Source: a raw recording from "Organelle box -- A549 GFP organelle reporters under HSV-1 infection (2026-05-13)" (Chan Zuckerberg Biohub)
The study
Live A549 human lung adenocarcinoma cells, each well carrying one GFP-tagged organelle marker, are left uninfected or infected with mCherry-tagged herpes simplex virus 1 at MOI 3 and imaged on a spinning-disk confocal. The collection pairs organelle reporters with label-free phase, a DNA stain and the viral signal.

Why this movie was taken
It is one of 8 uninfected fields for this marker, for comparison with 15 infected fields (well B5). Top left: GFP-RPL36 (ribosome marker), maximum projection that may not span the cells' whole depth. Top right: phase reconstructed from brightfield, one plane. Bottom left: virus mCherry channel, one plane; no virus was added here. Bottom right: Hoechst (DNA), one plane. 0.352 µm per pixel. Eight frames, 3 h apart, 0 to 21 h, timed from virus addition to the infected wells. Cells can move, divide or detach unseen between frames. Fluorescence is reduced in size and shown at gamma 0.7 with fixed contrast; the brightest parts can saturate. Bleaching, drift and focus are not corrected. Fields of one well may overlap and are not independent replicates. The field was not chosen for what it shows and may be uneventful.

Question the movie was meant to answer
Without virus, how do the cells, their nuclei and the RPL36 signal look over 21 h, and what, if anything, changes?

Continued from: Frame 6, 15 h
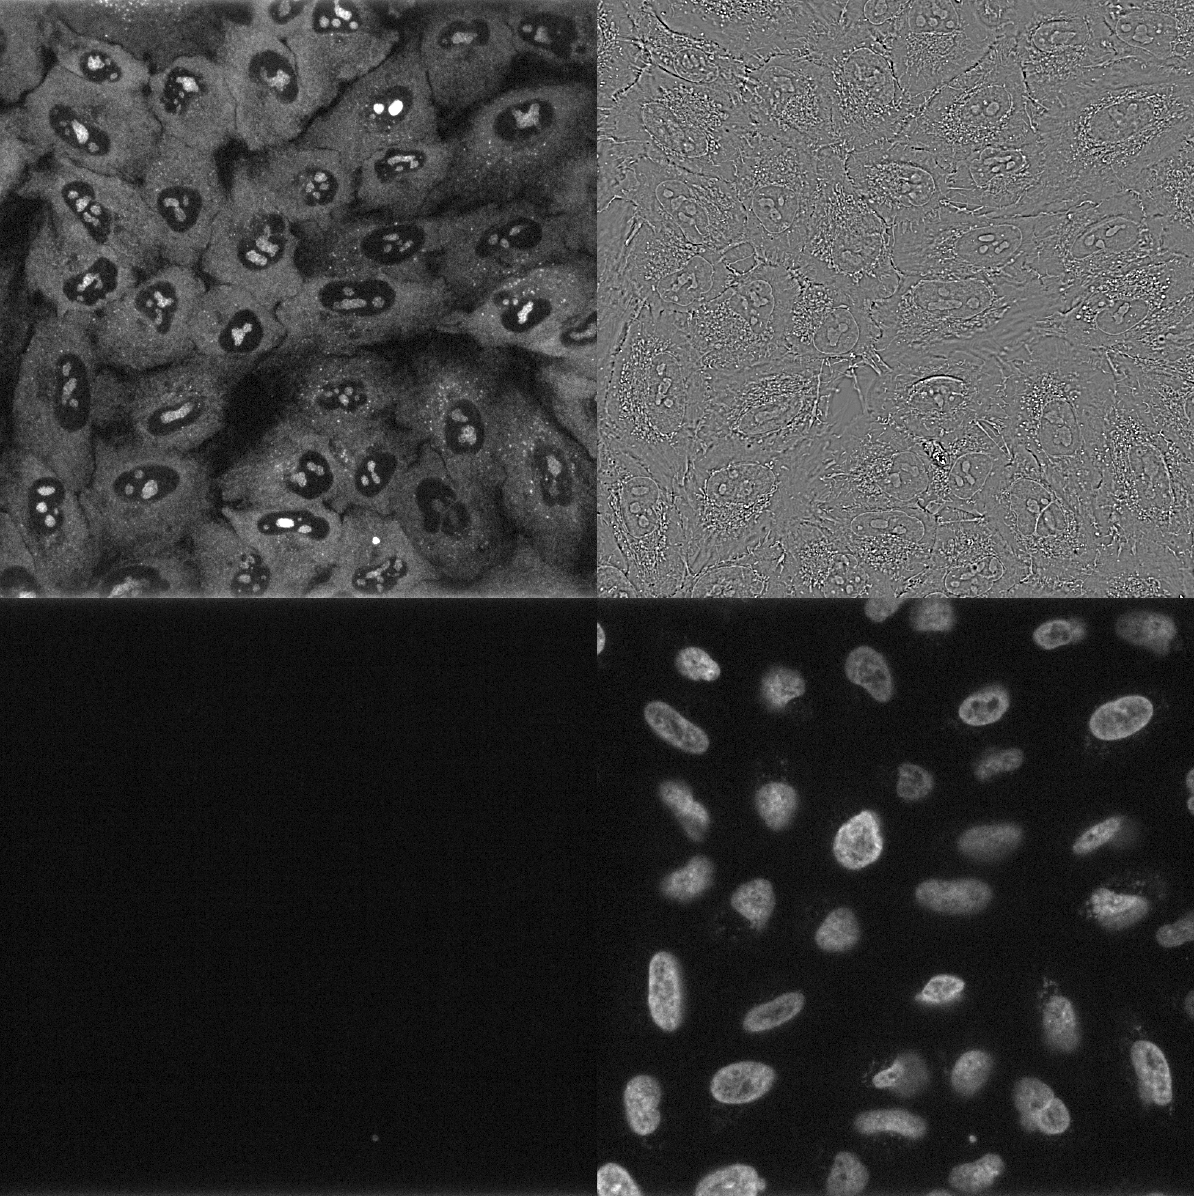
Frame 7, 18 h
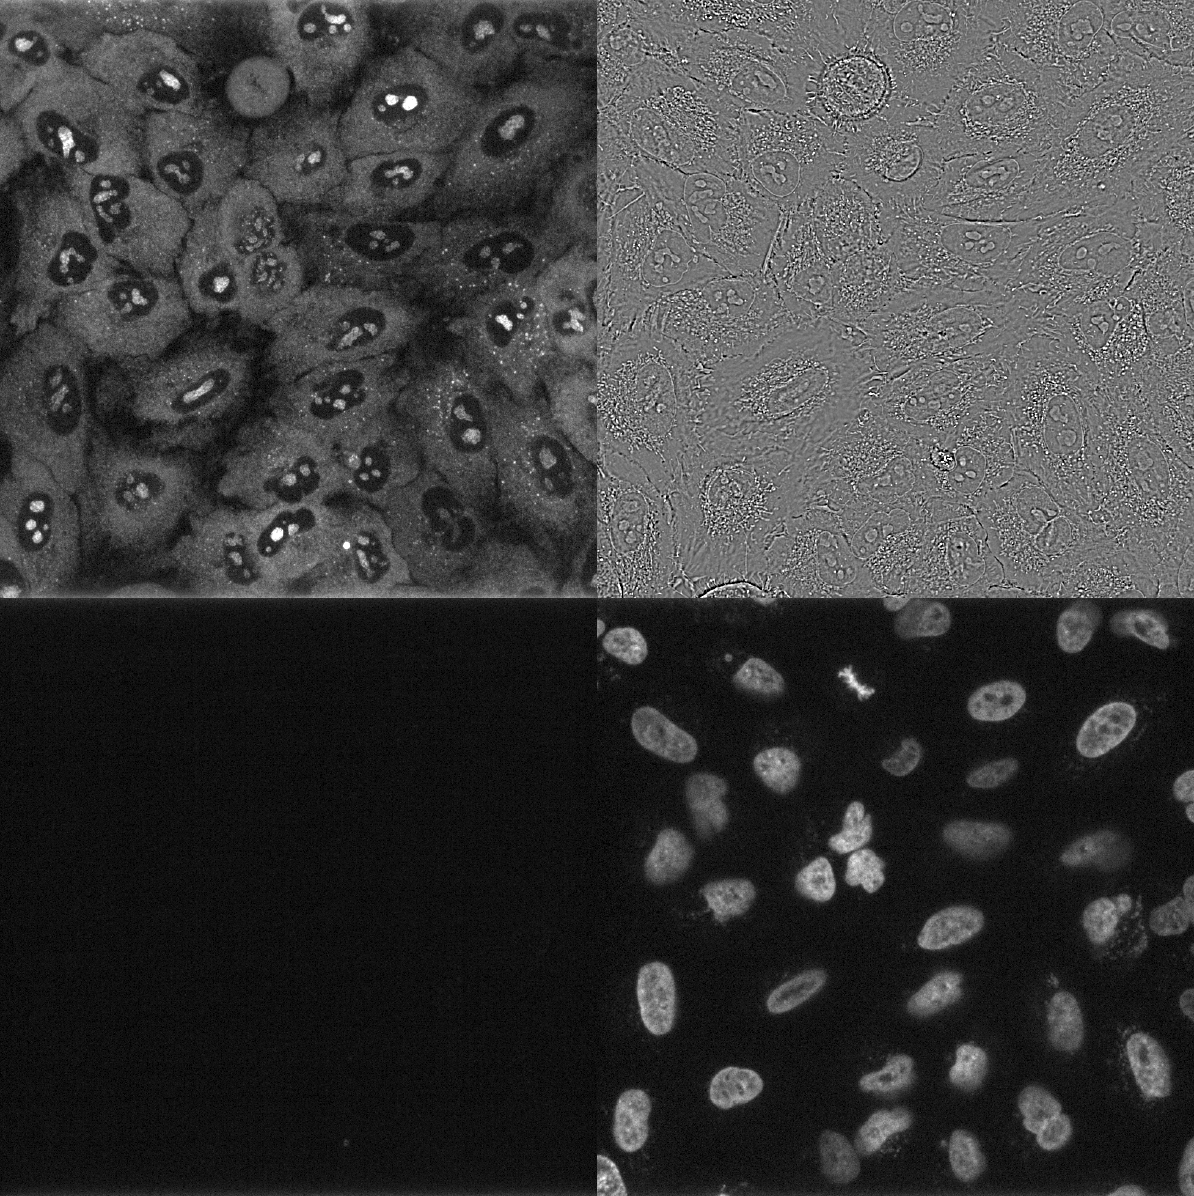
Division continues without virus, and one cell is now caught in metaphase. Near the top, a cell that was flat at 15 h has rounded up, held by radial retraction fibres, with its condensed chromosomes aligned in a plate seen edge-on. RPL36 fills this cell almost evenly, with no dark nucleoplasm or nucleoli, as expected once the nuclear envelope opens and nucleoli disassemble.

The central chromatin-bright nucleus has probably divided unseen into two lobed nuclei; the smoother third nucleus is probably a neighbour that moved in. The pair's many small RPL36 foci in a hazy nucleoplasm fit early G1, before nucleoli coalesce. A lower-left nucleus has turned hazy as its cell contracts. It may be next to divide, but the upper-right nucleus lost similar haze without dividing, so thickening alone could explain it. A rounded cell cut by the bottom edge may also be mitotic.

Several flat right-hand cells now carry clusters of bright RPL36 puncta beside the nucleus, denser than at 12 h. Hoechst specks have also multiplied around nuclei but mostly do not coincide with them; lysosomes or aggregates are possible.

The cell with one rod-shaped nucleolus has moved into the central gap, opening space behind it. The mCherry speck still tracks debris.

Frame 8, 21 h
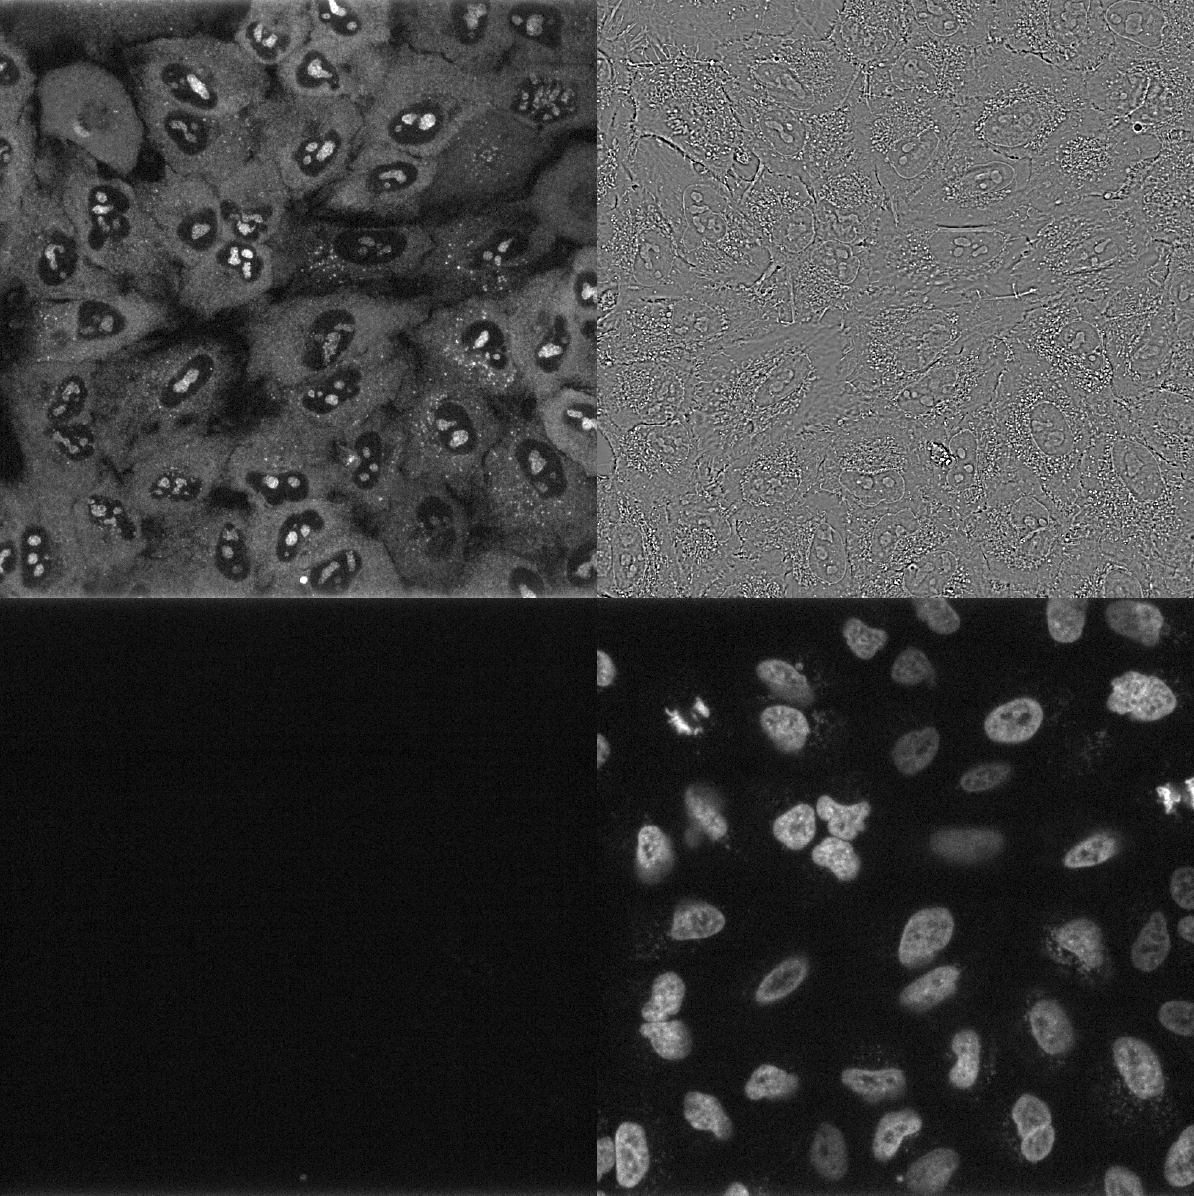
Division is still running at 21 h without virus, and two cells are now in mitosis, one at the upper left and one cut by the right edge. Both hold separated, condensed chromosome masses and no nucleoli-filled nucleus, fitting anaphase. RPL36 fills their cytoplasm evenly but is reduced around and between the masses, probably where the spindle excludes ribosomes. In the upper-left cell the masses look unequal, small chromatin pieces lie between them, and a bright RPL36 patch sits beside the larger one. Lagging chromosomes and persistent nucleolar material are possible. The 18 h metaphase cell has probably produced the two smaller nuclei just above its site, already with bright nucleoli.

At lower left, one oval nucleus has been replaced by two lobed nuclei facing each other, and the hazy nucleus flagged there has probably become another pair. The oval one was not strikingly hazy, so haze is not a reliable pre-division sign. The central pair's small foci have given way to fewer, brighter nucleoli in a dark nucleoplasm, confirming early G1.

At upper right, a large, convoluted nucleus with many small RPL36 foci lies near a cytoplasmic area without a visible nucleus. Failed or lopsided division is my guess.

Irregular nuclei and transient nucleolar loss therefore occur here without infection; viral mCherry remains absent.

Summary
Uninfected A549 cells kept RPL36-rich nucleoli, crawled and divided for 21 h. GFP-RPL36 marks large-subunit protein in nucleoli, where subunits are built, and in cytoplasm, where they translate. In interphase both pools stayed visible around a dark nucleoplasm.

Division interrupted this pattern. At 12 h a mid-left pair held compact chromatin, hazy RPL36 and only faint nucleolar spots; by 15 h both daughters had bright nucleoli again. A rounded metaphase cell at 18 h had nearly uniform RPL36, as expected when the nuclear envelope opens and nucleoli disassemble. Two probable anaphase cells at 21 h had even cytoplasmic RPL36, reduced around the chromosomes, and one kept a bright patch beside them. Other divisions, inferred from paired nuclei, probably began by 3 h. At 18 and 21 h, probable early-G1 nuclei held many small foci, and the 18 h pair later had fewer, brighter nucleoli.

Visible nuclei rose from about 26 to 45. Division and probably immigration cut open space from about 30% of the field to 3% by 15 h, although small gaps kept opening.

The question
The movie answers this partly. All eight frames show no viral mCherry signal; one speck tracks debris. An infected field at the same contrast shows clear mCherry by 9 h, so the channel would have revealed it. Without virus, cells stay attached, migrate, divide and crowd, with no clear death. Most nuclei are oval, but lobed ones occur from 0 h, and newly divided nuclei are often irregular. RPL36 stays nucleolar and cytoplasmic in most cells except around mitosis (12, 15, 18 and 21 h). Typical cytoplasmic RPL36 falls about 12% by 3 h and 17% by 21 h, so most of the drop is early; bleaching, focus or cell thickness could explain it. Hazy nuclei sometimes divided and sometimes cleared without dividing, so haze neither predicts division nor is specific to infection. Three-hour steps hide division timing and lineage, and ribosome production and translation were not measured.

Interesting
1. At 21 h, a large, convoluted upper-right nucleus with many RPL36 foci lies near cytoplasm without a visible nucleus. Its summed Hoechst is about 2.5 times the median and above its likely parent's at 18 h, so it may have kept nearly all the chromatin. Low confidence: the DNA image is one plane and overlapping nuclei are possible. Test with minute-scale H2B and membrane imaging in full stacks, then measure DNA content.

2. One lobed lower-right nucleus, or close pair, apparently persists from 0 to 21 h without a visible division. Its nucleolar RPL36 is already faint by 6 h, while phase shows nucleoli throughout, and its cytoplasmic RPL36 also falls. The reporter may be declining in an arrested cell, or ribosome assembly may be reduced. Low to moderate confidence: its identity crosses 3 h gaps, and projection depth could dim it. Test with continuous tracking, EdU, p21 staining and EU labelling of new rRNA.

3. Perinuclear Hoechst specks become evident by 12 h and multiply to 21 h, as they do in two other uninfected fields. Bright RPL36 puncta, present from 0 h, become fewer by 6 h, then build up in right-hand cells from about 9 h and are clear by 15 h; those two fields show no such late build-up. The two mostly do not coincide, although Hoechst is one plane and RPL36 a projection. Lysosomes may be collecting dye, and the RPL36 puncta may be aggregates, autofluorescence or ribosomes in lysosomes. Test with LysoTracker, cells lacking GFP or Hoechst, and autophagy inhibition.

